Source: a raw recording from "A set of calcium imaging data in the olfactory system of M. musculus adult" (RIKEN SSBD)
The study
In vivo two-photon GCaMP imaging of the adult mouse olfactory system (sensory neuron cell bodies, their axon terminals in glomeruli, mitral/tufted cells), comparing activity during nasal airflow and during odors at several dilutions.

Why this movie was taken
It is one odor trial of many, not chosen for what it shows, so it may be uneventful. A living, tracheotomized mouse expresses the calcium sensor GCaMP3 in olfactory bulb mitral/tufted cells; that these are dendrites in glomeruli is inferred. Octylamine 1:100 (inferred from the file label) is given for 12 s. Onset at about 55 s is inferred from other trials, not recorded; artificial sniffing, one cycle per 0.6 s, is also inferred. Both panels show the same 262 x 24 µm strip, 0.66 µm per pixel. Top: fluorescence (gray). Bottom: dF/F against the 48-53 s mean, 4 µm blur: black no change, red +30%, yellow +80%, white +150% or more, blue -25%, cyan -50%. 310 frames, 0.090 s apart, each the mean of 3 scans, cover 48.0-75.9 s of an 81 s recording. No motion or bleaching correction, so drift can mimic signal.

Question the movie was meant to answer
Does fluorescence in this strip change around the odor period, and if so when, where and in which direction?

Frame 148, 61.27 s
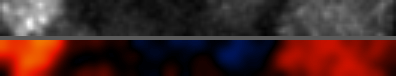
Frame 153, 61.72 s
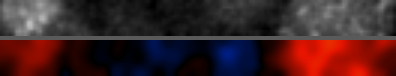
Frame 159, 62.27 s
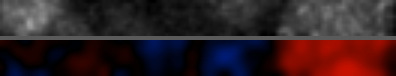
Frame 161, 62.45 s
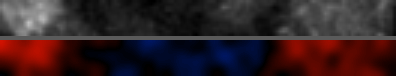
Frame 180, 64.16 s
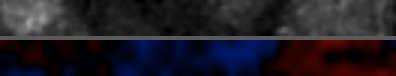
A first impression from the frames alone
Sniff pulses in one tuft may alternate strong and weak while the other tuft declines smoothly. Measured in the notes: first-tuft crests run about +42 (61.36 s), +17 (61.85 s shoulder), +23 (62.54 s), +15 (63.08 s), +19 (63.80 s), +14 (64.3 s), +17 (65.0 s), then a near miss. This is a strong-weak sequence. The intervals also alternate, about 0.5 to 0.55 s then 0.7 s, so weak beats come early. The opposite tuft's crests over 62.2 to 64.6 s fall steadily (+24, +20, +16, +10, +9) at more even spacing. The 'missed beats' may therefore be the extreme of a period-two pattern, not isolated failures. Inference: inhibition or refractoriness left by a strong external tufted cell burst outlasts one sniff as sensory drive weakens. Only about four pairs are available, later differences are a few percent, and the pattern breaks by 66.8 s.

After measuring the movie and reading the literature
Alternating strong-weak sniff pulses do not repeat
In one of four odor trials a patch of olfactory bulb dendrites pulsed strong-weak over eight successive artificial sniffs, but none of the three repeat trials shows significant alternation, so this is best read as a chance ordering of real but irregular pulses.

Two tests the claim needs could not be run: the sniff pressure was not recorded with the files, and the unaveraged scans are not supplied.

When a mouse receives regular artificial sniffs, dendrites of olfactory bulb output neurons brighten with each sniff. The first reader noticed that, late in an octylamine response, one tuft seemed to answer alternate sniffs strongly and weakly while the other declined smoothly, and proposed suppression carried from one burst to the next.

The pulses are really there. Eight successive left-tuft pulses from 61.4 to 65.6 s measure 46, 16, 35, 19, 31, 24, 31 and 11 units, alike in every sub-region and over three times estimated noise. Sampling, saturation and motion are too small to make them. Their intervals do not alternate beyond the first weak beat.

Alternation as a rule fails. It is seen in 1 of 4 trials; 0 of 3 repeats reach significance, with parity amplitude 2-5% of the mean pulse against 21% here. The window was chosen because it looked alternating: fixed-parity p is 0.02, but scanning all windows gives 0.08 for this trial and 0.28 over four. Had all repeats alternated at this strength, the test would have found it in 87% of simulations; had only one, about 44%. So a steady rule is disfavoured, but an occasional one is not excluded.

Some results lean the other way. Trial _9 has a short alternating stretch that breaks step, and as negative a lag-1 correlation as this trial. Subtracting the mid-strip signal nearly halves the alternation here, so part may be shared with surrounding tissue or airflow. Some right-tuft tests were also nominally significant, inconsistently.

What remains is untidy variation. Late in the response the left tuft's pulses vary by about 30% in three of four trials (10% in the fourth), against 12-13% in the right; pooled over 42 and 40 beats, 27% against 12%, p = 0.002. Single trials are mostly not significant, and early in the response the tufts do not differ by the same measure. Weak beats occur at unrelated times, and in one trial two weak beats precede two strong ones.

I conclude that the alternating order arose largely by chance (about 80%) from real, uneven pulses in this one strip. The cause of the unevenness is untested. The likely source paper, Iwata et al. 2017, could not be read; the nearest paper opened, PMC7378796, describes variable sniff-locking and, in the passages read, no alternation.

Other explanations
1. Burst after-effect (inhibition or refractoriness outlasting one sniff) giving transient period two: about 8%. For: main's sequence; _9's stretch; next left beat averages -0.11 SD after strong and +0.12 SD after weak. Against: detrending alone gives that size (shuffle lag-1 -0.17 to -0.18); 0 of 3 repeats significant.
2. Sniff-pump or shared airflow/neuropil alternation: about 7%. For: removing the mid-strip trace lowers main's parity from 0.21 to 0.12. Against: left-right beat residual correlations 0.23, 0.23, 0.43, -0.27, left-mid 0.20, -0.06, 0.47, 0.23; right tuft does not alternate in main (parity p = 0.48). No pressure trace, so not testable directly.
3. Imaging artefact: about 2%. Sampling at 6.66 frames per cycle spreads crests by at most 0.8 units where the template crest is 6.9; saturation zero in frames 151-200; right-region motion in the window SD 0.07-0.21 px. Averaging three scans into one 0.09 s frame smooths pulses and could alias a faster rhythm such as heartbeat; that cannot be tested without raw scans, but it should affect other regions too. Excerpting 48-75.9 s does not bear on it; choosing the 61.4-65.6 s window does, and the window scan accounts for that.
4. Slow irregular left-tuft fluctuation superposed on regular pulses: about 3%. Repeats show varying low-frequency power (0.45 Hz in _8; 0.65 and 1.1 Hz in _9), and pre-odor left pulses are also uneven (CV 0.27, 0.44, 0.31, 0.32).

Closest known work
Nearest opened: PMC7378796 (passages read): sniff-locking of sensory terminals, mitral and tufted cells by calcium imaging and patch; calls sensory neuron sniff-locking somewhat variable. Same: sniff-by-sniff pulses and variability. Differs: no two-cycle alternation in the passages read. Left as new after testing: nothing established; uneven late pulses in one of two tufts are a small descriptive detail.
PMC3610170 (passages read): mitral/tufted calcium modelled as summed sniff-triggered responses whose amplitude decays with sniff number. Same: declining sniff pulses. Differs: no alternation in the passages read.
PMC5179112 (passages read): respiration-triggered inhibition gates mitral/tufted responses to inputs. Differs: no carry-over to alternate sniffs in the passages read.
PMC4585128 (abstract only): habituation to prolonged odor reflects reduced input; relevant to the decline.
Searches for alternate-cycle, skipping or period-two bulb responses returned no bulb match; beat-to-beat calcium alternans appeared only for heart (titles and abstracts).

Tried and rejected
Gray-panel traces with gamma inverted, all four trials; demodulated and trough-to-crest beat sizes; lag-1 correlation, parity index, turning points and alternating-run length against shuffles, with a scan of all 8-beat windows; half-frequency spectra; tuft sub-regions; sampling simulation; registration; saturation; right tuft and mid-strip comparisons; injected-alternation controls; after the check, variance tests in three windows, mid-strip subtraction, pre-odor beats and one-of-three power. A check failed at motion estimation and was rerun. Right-tuft oddities not pursued: scan p = 0.005 in main (demodulated; 0.19 trough-to-crest), 0.04 and 0.08 across four trials; repeats' pooled parity p = 0.03 late but 0.55 over the full decline, and _8 alone p = 0.02 over the full decline. They are a few of many tests, disagree between measures or windows, and concern the tuft said to be smooth. Registration used the right region only. Motion in repeats was larger (y SD 0.29-0.65 px), so some of their beat variation could be motion. Not testable: 28 Hz scans, sniff pressure.

